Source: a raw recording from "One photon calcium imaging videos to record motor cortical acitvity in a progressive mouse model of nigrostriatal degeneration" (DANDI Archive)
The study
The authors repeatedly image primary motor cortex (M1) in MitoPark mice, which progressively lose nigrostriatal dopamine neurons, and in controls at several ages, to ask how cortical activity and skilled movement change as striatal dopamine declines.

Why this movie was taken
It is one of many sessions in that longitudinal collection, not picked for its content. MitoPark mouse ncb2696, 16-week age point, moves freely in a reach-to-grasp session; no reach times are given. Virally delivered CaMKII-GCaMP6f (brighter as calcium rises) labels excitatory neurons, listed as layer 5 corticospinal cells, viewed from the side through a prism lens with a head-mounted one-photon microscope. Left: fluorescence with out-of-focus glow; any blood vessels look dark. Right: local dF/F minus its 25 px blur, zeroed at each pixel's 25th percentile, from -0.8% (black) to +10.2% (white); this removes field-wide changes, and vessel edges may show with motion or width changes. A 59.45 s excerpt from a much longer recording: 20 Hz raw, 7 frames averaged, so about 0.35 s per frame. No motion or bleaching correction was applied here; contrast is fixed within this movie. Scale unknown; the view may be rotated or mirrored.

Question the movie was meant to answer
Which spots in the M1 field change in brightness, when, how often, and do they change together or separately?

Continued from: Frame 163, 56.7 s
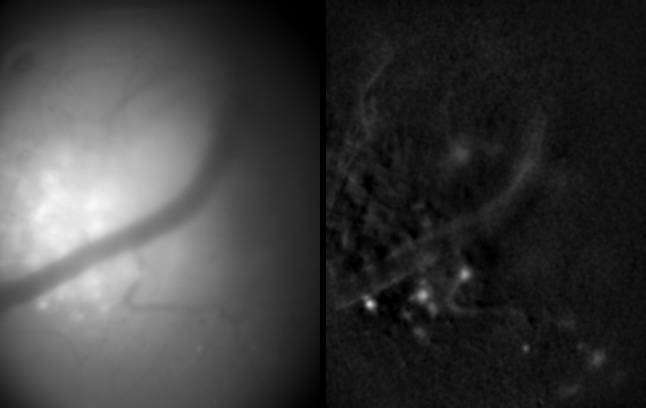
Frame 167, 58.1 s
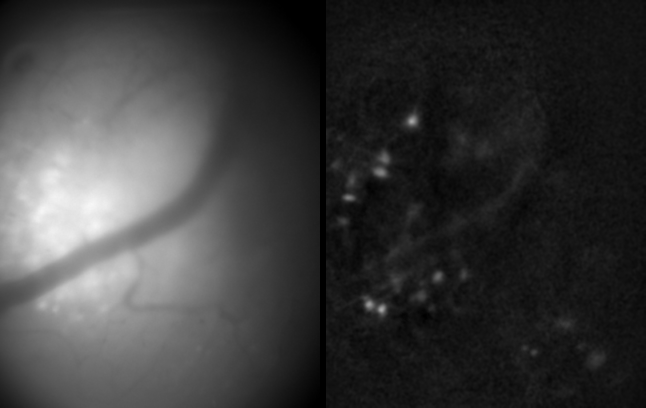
Firing swings back to the more fluorescent side of the vessel, where neurons join in steps. An isolated cell and two nearer the field edge appear by 57.4 s. The isolated cell keeps gaining calcium to 58.1 s, while the lower edge cell is already fading. Between them a stacked pair, probably two somata, emerges at 57.7 s and strengthens. Starts within about a second could reflect partly shared input, but the different time courses argue against one synchronous volley. The embossed texture clears by 57.4 s, so the first onsets may be partly unmasked by the tissue settling back; the later rises are more trustworthy.

Across the vessel, the cell beside the fine branch and the middle cell lose calcium. A cell between them switches on at 57.4 s and eases by 58.1 s, when a new source jumps beside the former dominant neuron, which is still fading.

The diffuse patches near the bend rebrighten together at 57.4 to 57.7 s, then fade, so they are not always independent. The small vessels' quick return favours movement over reduced blood.

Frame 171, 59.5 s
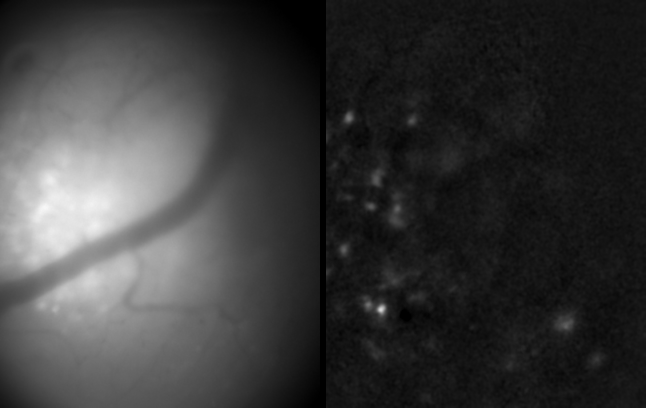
The neurons keep handing activity on as the excerpt ends. The isolated cell loses calcium steadily from 58.1 s and the stacked pair is nearly quiet by 58.8 s, while neighbours start in steps: one at 58.4 s, one closer to the vessel at 58.4 to 58.8 s, a two-lobed group at 59.1 s and a lone cell farther from the vessel that is brightest at 59.5 s. The neuron that dominated this side until about 23 s, silent for nearly half a minute, also begins to rise at 59.1 to 59.5 s.

Across the vessel, one of the two adjacent cells surges to near saturation by 58.4 s, then eases as its partner weakens, so they are driven separately. The middle cell's site sinks below its usual level and stays there, so it is probably a regularly active neuron that has paused rather than a background-subtraction halo. Beyond the fine branch, a diffuse, probably deeper source builds.

Over this minute, cells fire in separate bouts, each a rise within about a second followed by a slow decay of roughly 2 s. Bouts start no closer together across the field than independent cells would by chance. Without reach times or a control, neither behaviour nor dopamine loss can be linked to this pattern.

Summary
In this M1 field, excitatory neurons, listed as layer 5 corticospinal cells, pass activity among small, changing subsets. Each bout is a rise within about a second, as spiking admits calcium, followed by a near-exponential decay with a time constant of about 2 s. Cells held high for longer show repeated rises, so they are probably spiking again before the last signal clears.

Four compact sources beside the large vessel and a far pair were active at 0.0 s, but the set had changed by 3.8 s; one of the four fired again at 7.7 s. One cell across the vessel climbed from about 5 to 12.6 s, then decayed. On the more fluorescent side, a neuron dominated from about 10 s, gained calcium until about 20 s and cleared by 27 s. Firing then shifted across the vessel, where one cell fired bouts peaking near 26 and 28 s and another peaked near 41, 45 and 54 s. Neighbours followed in turn to 59.5 s. No rise stands out as a population volley.

Large-vessel changes mostly follow tissue shifts under one pixel, with its width nearly constant; one small vessel stayed dark from about 19 to 24.5 s, which movement explains less well.

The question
Largely. Compact sources, probably somata, brighten on both sides of the large vessel and beyond its fine branch; diffuse sources are probably deeper cells or neuropil. About 110 sites show roughly 250 rises in the minute, typically two each and up to about eleven. They change separately: in any one-second window at most 10 sites start together, while independent cells would reach 13 in one run in twenty, and an added ten-cell volley would have been detected. The rises at 34.3 to 35.0 s are within chance. Only sources almost touching start together more often than chance, which optical overlap could cause. Spike rates and sub-second synchrony remain unresolved because of frame averaging, overlap, movement and removal of field-wide changes. Without reach times or matched groups, links to behaviour or dopamine are untestable.

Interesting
1. Some neurons may be regularly active and pause. One site across the vessel is bright at 0.0 and 28.7 s but below its usual level at 13.6 and 59.5 s, and two beyond the fine branch do the same. Each enters the pause along its ordinary decay, so lost spiking is enough and inhibition is not needed. Fairly sure, because raw fluorescence falls too. Record spikes or image interneurons to find the cause.

2. Slow fading is probably a property of the cell and indicator, not tapering firing. Across 110 declines the time constant has a median of 1.9 s, and it varies less within a cell than between cells. Two control movies give medians of 1.5 and 2.0 s, so it is not specific to MitoPark. Long expression is known to slow GCaMP6m signals (PMC9699699). Fairly sure; calibrate against recorded spikes.

3. Thin processes brighten with somata at 24.5 and 45.1 s. One loses about two thirds of its signal by 27.3 s while its soma loses about a third, then partly returns with the next bout. Dendritic calcium may clear faster than somatic calcium. Low to moderate confidence, because the process is faint. Sparse labelling with two-photon imaging of both would test it.

